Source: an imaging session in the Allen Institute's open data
# A steady cortex behind a wandering eye: deep visual neurons in a mouse that gave up its task

One neuron in this mouse's primary visual cortex answered a particular photograph on 169 of 169 showings. On 70 other showings of the same photograph it never answered. The mouse was sitting still in both cases. What separated them was where its eye was pointing, and the gap between the two ranges of eye position was only about three degrees.

That cell is an extreme case of something that runs through the whole recording. The excitatory neurons here seem to change their favourite pictures as the hour passes, and again when the mouse runs. Much of this apparent fickleness follows the eye. With the eye in the same place, the circuit gives much the same answer forty minutes later. Arousal goes with something different: how strongly the cells respond, and whether the tissue answers a flash once or rings at three to four cycles per second.

## The circuit and the experiment

Primary visual cortex receives the retinal image by way of the thalamus. Each of its neurons responds to a small region of that image, its receptive field, which moves across the world whenever the eye moves. The neurons studied here lay 375 µm below the surface, around the top of layer 5. That layer combines thalamic and local input and sends the result to other cortical areas and to subcortical targets.

The mouse, a male nearly five months old, made the calcium indicator GCaMP6f in its excitatory neurons. A two-photon microscope followed 181 cell outlines in one plane, 31 times a second. About a dozen are probably duplicates, and dropping them leaves the main results intact. The microscope also recorded the neuropil, the mesh of axons and dendrites between cell bodies, which gives a pooled measure of nearby activity. Its glow has been subtracted from the cells' signals.

The mouse was head-fixed on a running disc. For an hour, a photograph flashed for 250 ms every 750 ms, repeating until one of seven others replaced it. Licking after a change earned water. About one flash in twenty was left out. These pictures were the animal's second set, and it had seen them in six earlier sessions. Five minutes of grey screen came before and after the task, followed by ten repeats of a short film.

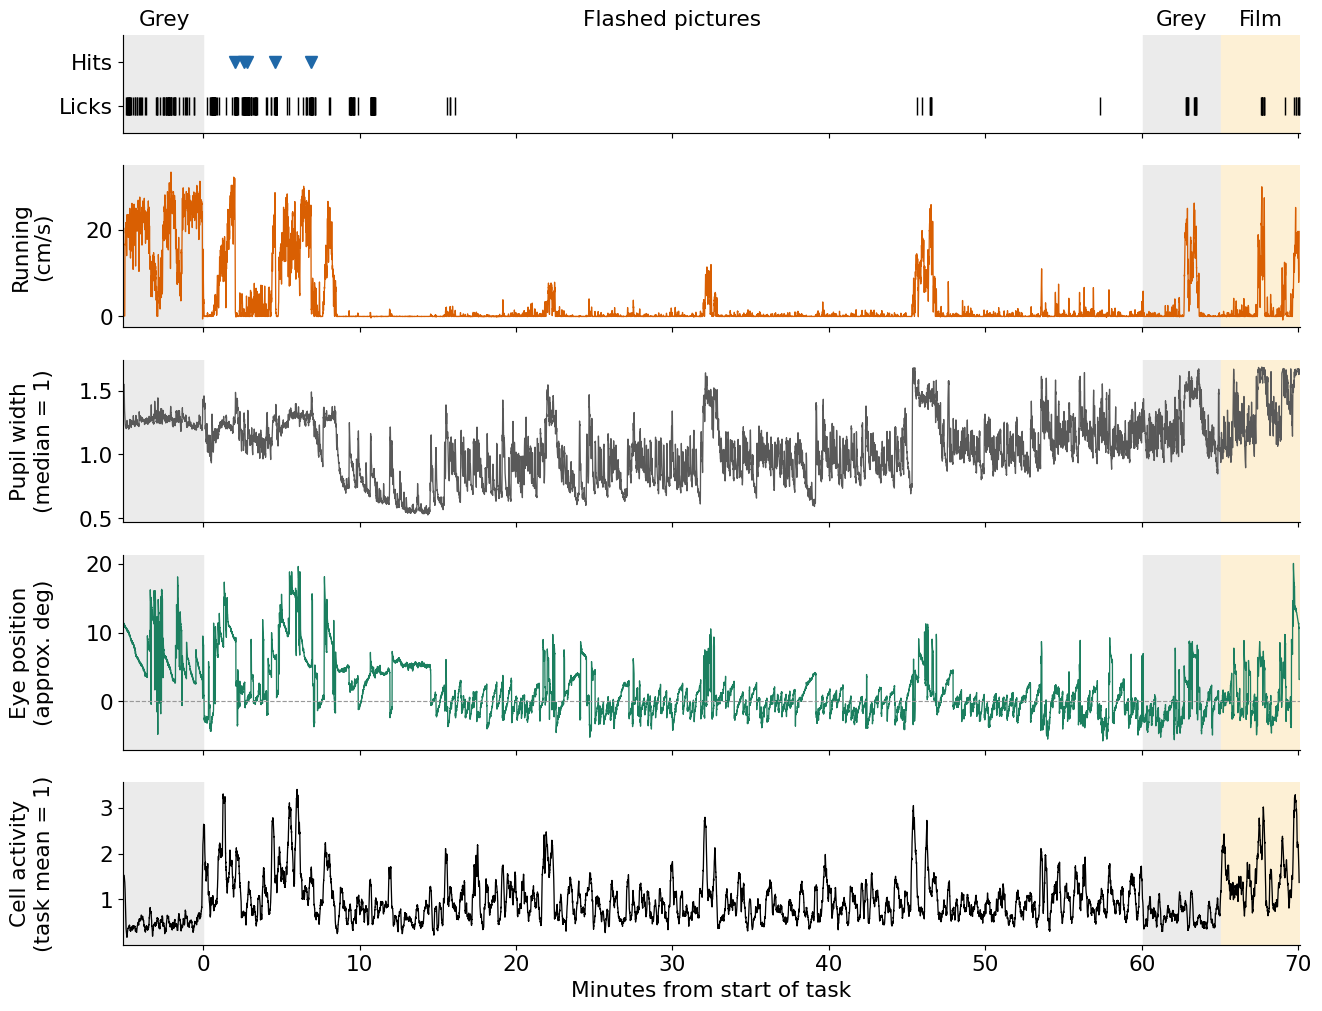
On this day the mouse hardly played. It caught 5 of 338 changes, the last at seven minutes, and then missed 307 in a row. After the ninth minute it sat still 90% of the time. Its pupil, an index of arousal, varied nearly threefold in width over the hour.

The eye kept moving. During most of the long rest it crept sideways at about 0.15° per second and was pulled back by quick jumps, or saccades, of about 3°. During running it typically sat about 8° from its resting position. All angles here are estimated from the size of the eye in the video, so their ratios are more trustworthy than their absolute values.

## 1. The cells kept identifying pictures that the mouse ignored

The neuropil began to brighten about 60 ms after each picture appeared. The cell bodies were selective and sparing. Of the 181, 156 distinguished among the pictures, and 138 of those gave more than half their best response to only one or two. About 5% of cells produced a detectable calcium event on a given flash. The typical selective cell answered its favourite on only about one flash in nine, although calcium imaging misses many isolated spikes.

Together the cells were dependable. A simple weighted readout of their activity, tested on flashes it had not been trained on, named the picture 94% of the time, against 12.5% by chance. It scored 93% in the first seven minutes and 94% afterwards. It still reached 87% when the pupil was at its smallest, and 88% on the first flash of the 307 missed changes.

The mouse's failure therefore did not come from a lack of picture information in this patch of cortex. Low motivation is the natural guess, but the recording does not show the cause.

## 2. A few degrees of eye movement change which cells answer

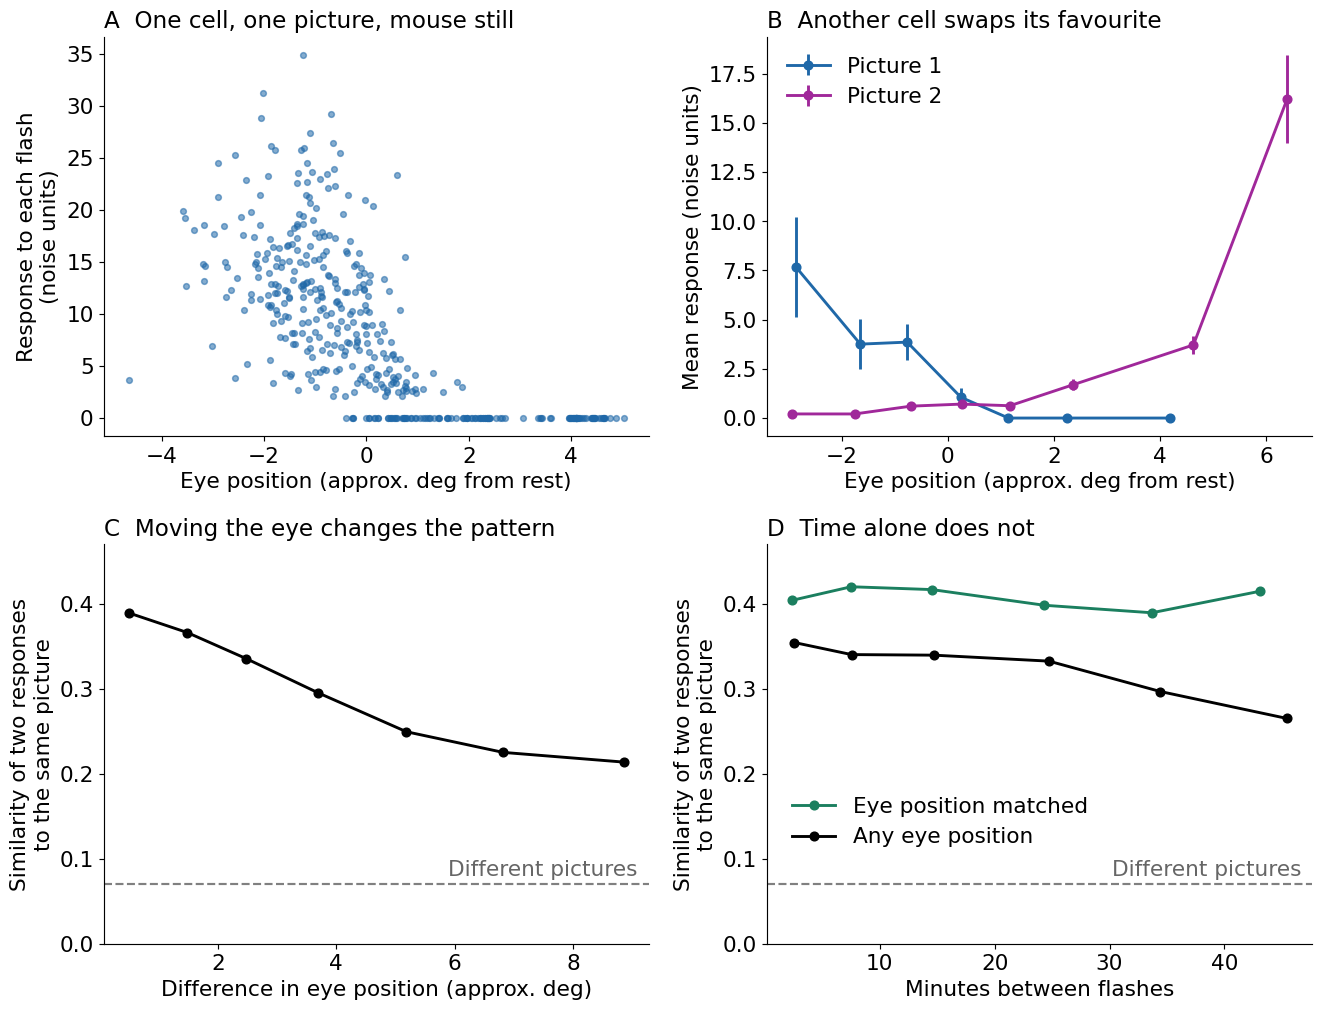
Panel A shows the cell described at the start. Panel B shows another, which favours one picture when the eye is to one side of rest and a different picture when it is to the other.

These are chosen examples, but the effect is common. Of 144 cells that were selective while the mouse sat still, 44 (31%) changed their response to their favourite picture with horizontal eye position, after allowing for pupil size, elapsed time and movement of the brain. Sliding the eye record out of register with the neural record left almost none. Half preferred each direction, so the population as a whole did not simply become more or less excitable.

The pattern across cells changed accordingly (panel C). Two responses to the same picture had a correlation of 0.39 when eye positions agreed to within a degree. This fell to 0.25 at a separation of about 5° and 0.21 at about 9°. Responses to different pictures correlated at 0.07. A 5° shift thus erased over 40% of the resemblance that belonged to the picture. The resting eye tended to creep as the pupil narrowed, but the decline was just as steep between flashes matched for pupil size. The film showed the same decline, from 0.44 to 0.22 for shifts of 6–10°.

The change took only seconds. When a saccade fell within a run of identical pictures, the pattern moved in the direction predicted from other parts of the session in 124 of 137 cases, including 66 of 70 with the mouse still. Eye position accounted for 9% of the flash-to-flash variation left after picture identity, more than running (7%) or pupil size (5%). These overlap, but eye position alone could claim 3.6%, against under 1% for either rival. Most of the variation remains unexplained.

The probable mechanism is plain geometry. A small rotation slides an edge into or out of a receptive field, and the cell's firing threshold turns that graded change into an almost all-or-none one. In keeping with this, a cell's dependence on eye position for its best picture said little about that for its second best (correlation 0.16). However, 15 of the 20 cells clearly affected for two or more pictures leaned the same way for each. A direct signal about eye position may therefore contribute as well.

## 3. Running turns up the volume, and the eye changes the tune

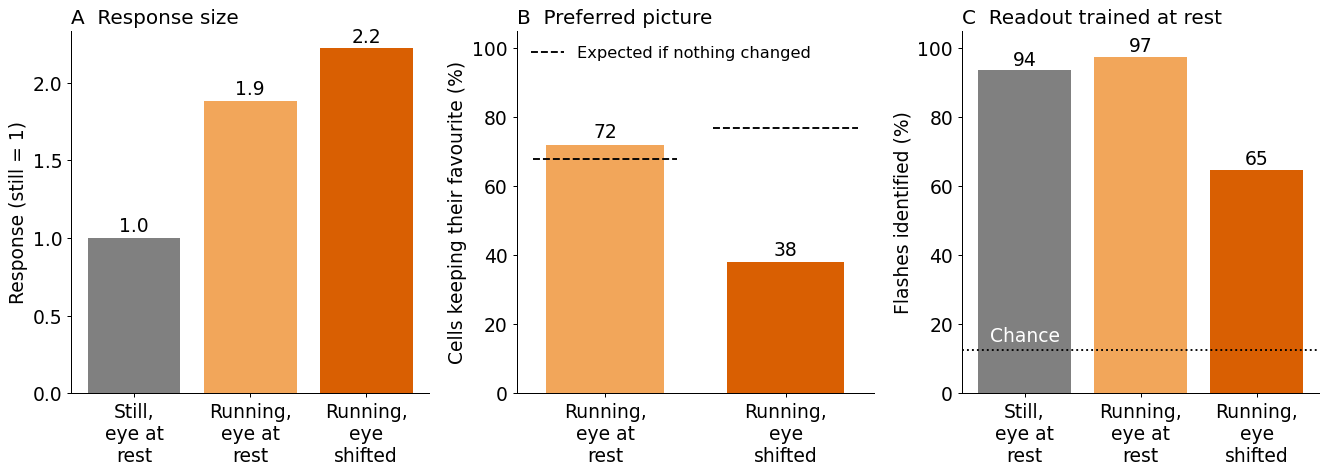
Running roughly doubled the response to a flash. It also seemed to rearrange the cells' preferences. The two effects can be separated because the mouse sometimes ran with its eye near the resting position.

On those 195 flashes, responses were 1.9 times their resting size, yet preferences held. Among the 70 or so most responsive cells, 72% kept their favourite picture. That matches the 68% expected from an equally small sample of resting flashes. A readout trained only on the resting animal named 97% of these pictures.

On 403 running flashes with the eye displaced by about 9°, only 38% of the cells kept their favourite, against 77% expected. The resting readout fell to 65%, with an uncertainty of about 15 points either way. The information was still present, since a readout trained across all eye positions scored above 90% on the same flashes. The cells were representing the pictures with a different cast.

Running with a displaced eye was faster, and three-quarters of it came in the first nine minutes. A smaller gap remained at similar slow speeds (98% against 77%) and in the later bouts alone (99% against 84%). A displaced eye also upset preferences when the mouse was still.

The amplification did not need locomotion either. In the still mouse, the cells' responses were about 1.9 times larger with a wide pupil than with a narrow one, although the neuropil's response did not grow. Amplification did seem to need something to look at: a minute of running in front of the grey screen raised activity by only 8%. Work in more superficial layers likewise found that running boosts excitatory cells during visual stimulation but has little effect in darkness (Pakan and colleagues, eLife, 2016). The likely cause is a neuromodulatory change in how strongly thalamus and cortex pass on their input, which this recording cannot observe directly.

## 4. Most of the apparent drift follows the eye

Taken at face value, the circuit looks unstable. Only 41% of the most responsive cells had the same favourite in the first ten minutes as during later rest, where sampling noise alone would have left 84%. Even in the still mouse, the similarity between two responses to one picture fell by a quarter as the interval grew from a few minutes to more than forty.

This was not a gradual slide. It came almost entirely from the first quarter of an hour, when the eye sat 2–3° away vertically and often several degrees sideways. Later responses resembled one another at about 0.35 whatever the interval, but resembled the early ones at only 0.24. The effect of eye position, measured in the later period alone, predicts a fall to 0.26.

When both horizontal and vertical eye position were matched, similarity stayed between 0.39 and 0.42 at every interval (panel D of the eye-position figure), though matching also leaves out much of that early period. With the eye at rest, the last ten minutes agreed with the earlier resting period as well as sampling allows.

The account is not complete. Eye-matched pairs that did include the first quarter of an hour reached only about 0.31. In the first ten minutes, flashes with the eye horizontally at rest gave 52% agreement on favourites, against 69% expected. The vertical offset may explain the latter, but an early change in the cells or their state cannot be excluded.

Other work has shown that changes in arousal and running can pass for drift in visual cortex (Sadeh and Clopath, eLife, 2022). This session points to eye position as a further source. It says nothing about drift across days.

## 5. In the resting mouse, flashes set the tissue ringing

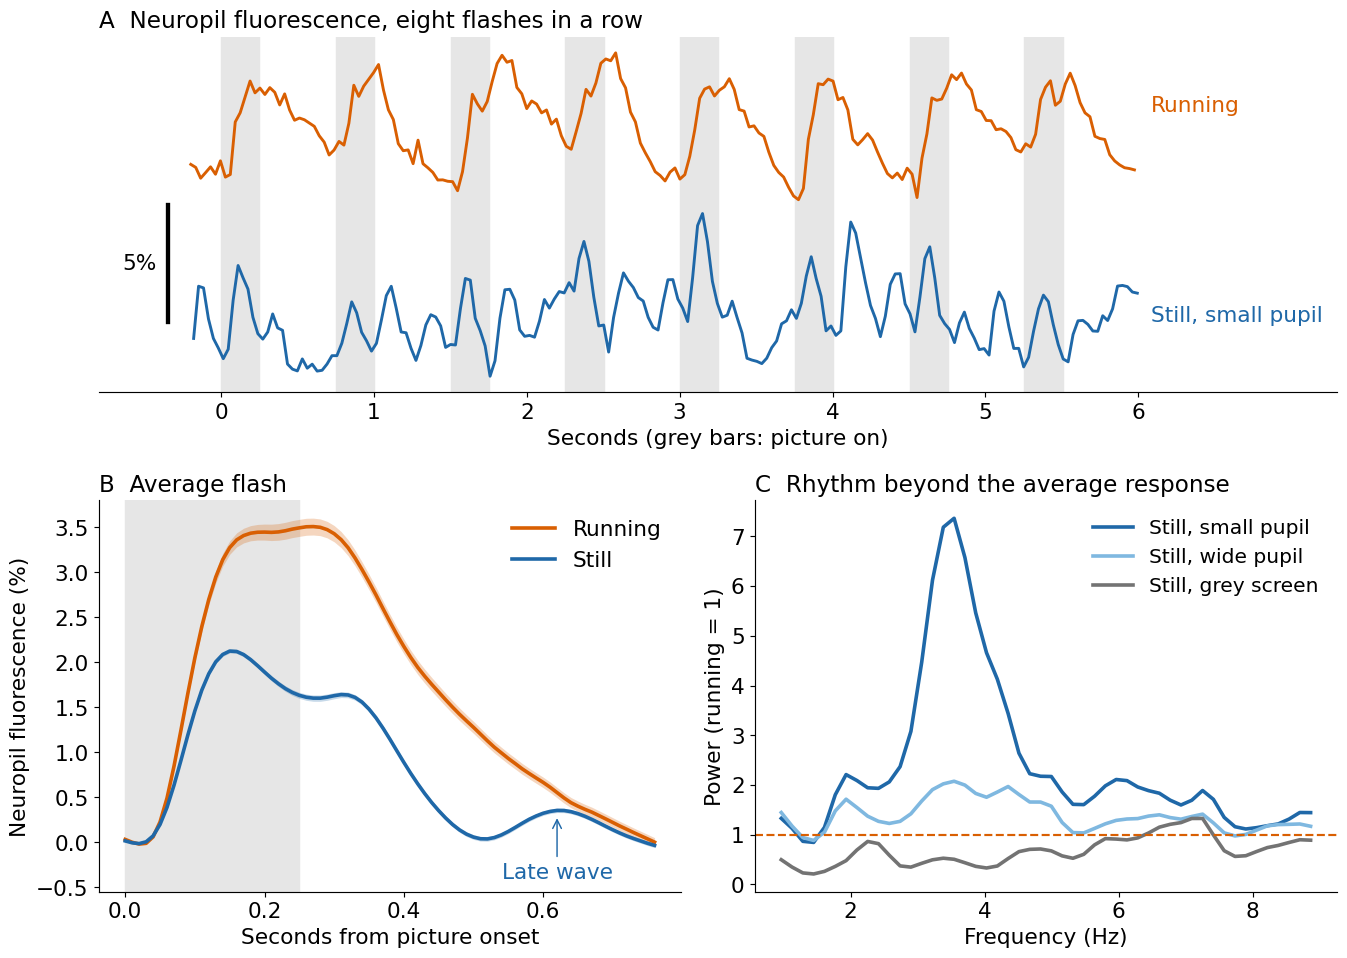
During running, each flash produced one broad wave in the neuropil. During rest it produced three crests, at about 0.15, 0.31 and 0.62 seconds. The second could be a response to the picture's disappearance. The third came 370 ms after the screen had gone grey. It was not anticipation of the next flash in any obvious sense, since the mouse had stopped responding and the wave faded during its most alert moments. It vanished in both early and late bouts of running, and shrank to a shoulder in stillness when the pupil was widest.

Single trials showed a rhythm that went beyond this average shape and peaked near 3.5 Hz. Its power was about seven times the running level when the pupil was small, and twice that level when the pupil was wide. Cell bodies took part. During strong ringing, their large calcium events were twice as frequent at one phase of the cycle as at the least favourable phase.

The flashes drove the rhythm. Its amplitude fell by nearly 40% when a single flash was left out. On the grey screen, at matched pupil size, power in this band was less than a third of that during the task, although the pupil there never became small. Shaking of the brain is an unlikely source, because image motion at these frequencies had about ten times less power at rest than during running.

Visually evoked 3–5 Hz oscillations are known from intracellular recordings in mouse visual cortex (Einstein and colleagues, Journal of Neuroscience, 2017), and have been tied to the loop between cortex and thalamus (Nestvogel and McCormick, Neuron, 2022). One reading is that low arousal leaves this loop prone to rebound, and each flash gives it a push. Flashes 750 ms apart arrive every two or three cycles, which may help sustain it. Familiarity with a stimulus also promotes a similar rhythm (Gao and colleagues, Journal of Neuroscience, 2021), but one session cannot test that contribution.

## 6. Picture changes register more in the neuropil than in the cell bodies

The first flash of a new picture drove the neuropil 1.75 times as strongly as later repeats of that picture. By the second flash the ratio was down to 1.11. The boost was undiminished in practical terms after the last hit (1.73), although the changes no longer drew a timely lick and did not measurably widen the resting mouse's pupil. This fits the proposal that synapses tire with repetition and so hold an automatic memory of the previous picture (Hu and colleagues, PLoS Computational Biology, 2021).

The deep cell bodies showed less of it. Their ratio lay between 1.0, meaning no boost, and 1.5, depending on how lingering calcium and neuropil glow are counted. It was generally smaller for a cell's favourite picture than for the others. One of the strongest cells did the opposite of adapting, doubling its response over five repeats. Such build-up could reflect circuit sensitisation or the indicator's own nonlinearity. Unlike the neuropil, the cell bodies lost much of their boost once the mouse quit, falling from 1.42 to 1.12 on an intermediate measure, though running declined at the same time.

The mouse's own eye movements stirred these cells more than a new picture did. The flash after a saccade of 3° or more drew at least twice the usual response. Part of that was arousal, since four in five such saccades at rest came with a widening pupil, and activity was already rising on the preceding flash. With arousal allowed for, the response was still enlarged by about 50%, against 16% for a change of picture on the intermediate measure. In the neuropil the two boosts were of similar size.

A saccade may bring untired inputs into play, but it can also act without a picture. Saccades on the opening grey screen, while the mouse ran, raised the cells' activity by about 80%, although those on the final grey screen stirred only the neuropil. The pulvinar, a thalamic nucleus, is known to send a non-visual saccade signal to this cortex (Miura and Scanziani, Nature, 2022).

A missing flash produced no population-wide alarm. Activity fell about 18% below its level in the preceding gap. Six cells brightened consistently, and all six were among the twenty most active on the grey screens. Some merely returned to their background level, but the three clearest reached about two to five times their resting grey-screen activity. They may be rebounding from suppression by the pictures.

## 7. Spontaneous activity and position say little about preference

With nothing on the screen, the resting population remained three-quarters as active as it was during the flashes. Ten cells supplied half of that activity.

Pairs of cells that fluctuated together on the final grey screen also tended to share their flash-to-flash fluctuations during the task. The relationship was modest, with a correlation of about 0.1 across all cells and 0.25 among the 60 most often active. Its link to shared picture preference was marginal, at about 0.04 or less. The relationship was weak or absent on the opening grey screen, when the mouse ran almost continuously. It largely survived allowing for pupil size and the pooled neuropil signal, so general arousal does not readily explain it. Inputs or connections shared by particular cells are a better guess than a replay of the pictures.

Neighbouring cells were no more alike in taste than distant ones. Beyond 20 µm, where outlines rarely overlap, 13% of pairs shared a favourite at every distance across the field, which is about chance. Shared fluctuations were weak and declined only slightly with distance, from 0.027 to 0.019.

Nor were the unselective cells simply blind. The film drove 138 cells repeatably, including 18 of the 25 that had not distinguished the photographs. Whether two cells liked the same photographs did not predict whether they liked the same moments of the film (correlation 0.01).

## What this session adds

These observations come from one plane in one disengaged mouse. Eye position and arousal varied on their own rather than under experimental control, and receptive fields were not mapped. Within those limits, a cell's "favourite picture" is probably a match between its receptive field and whichever fragment of the picture the eye happens to deliver. The cells keep that match steadily, and arousal mainly changes the strength and rhythm of their reply. Several different patterns in this layer can therefore mean the same photograph. That need not trouble the circuits downstream, since one fixed weighting of these cells recognised the pictures across eye positions, provided it had been trained across them.

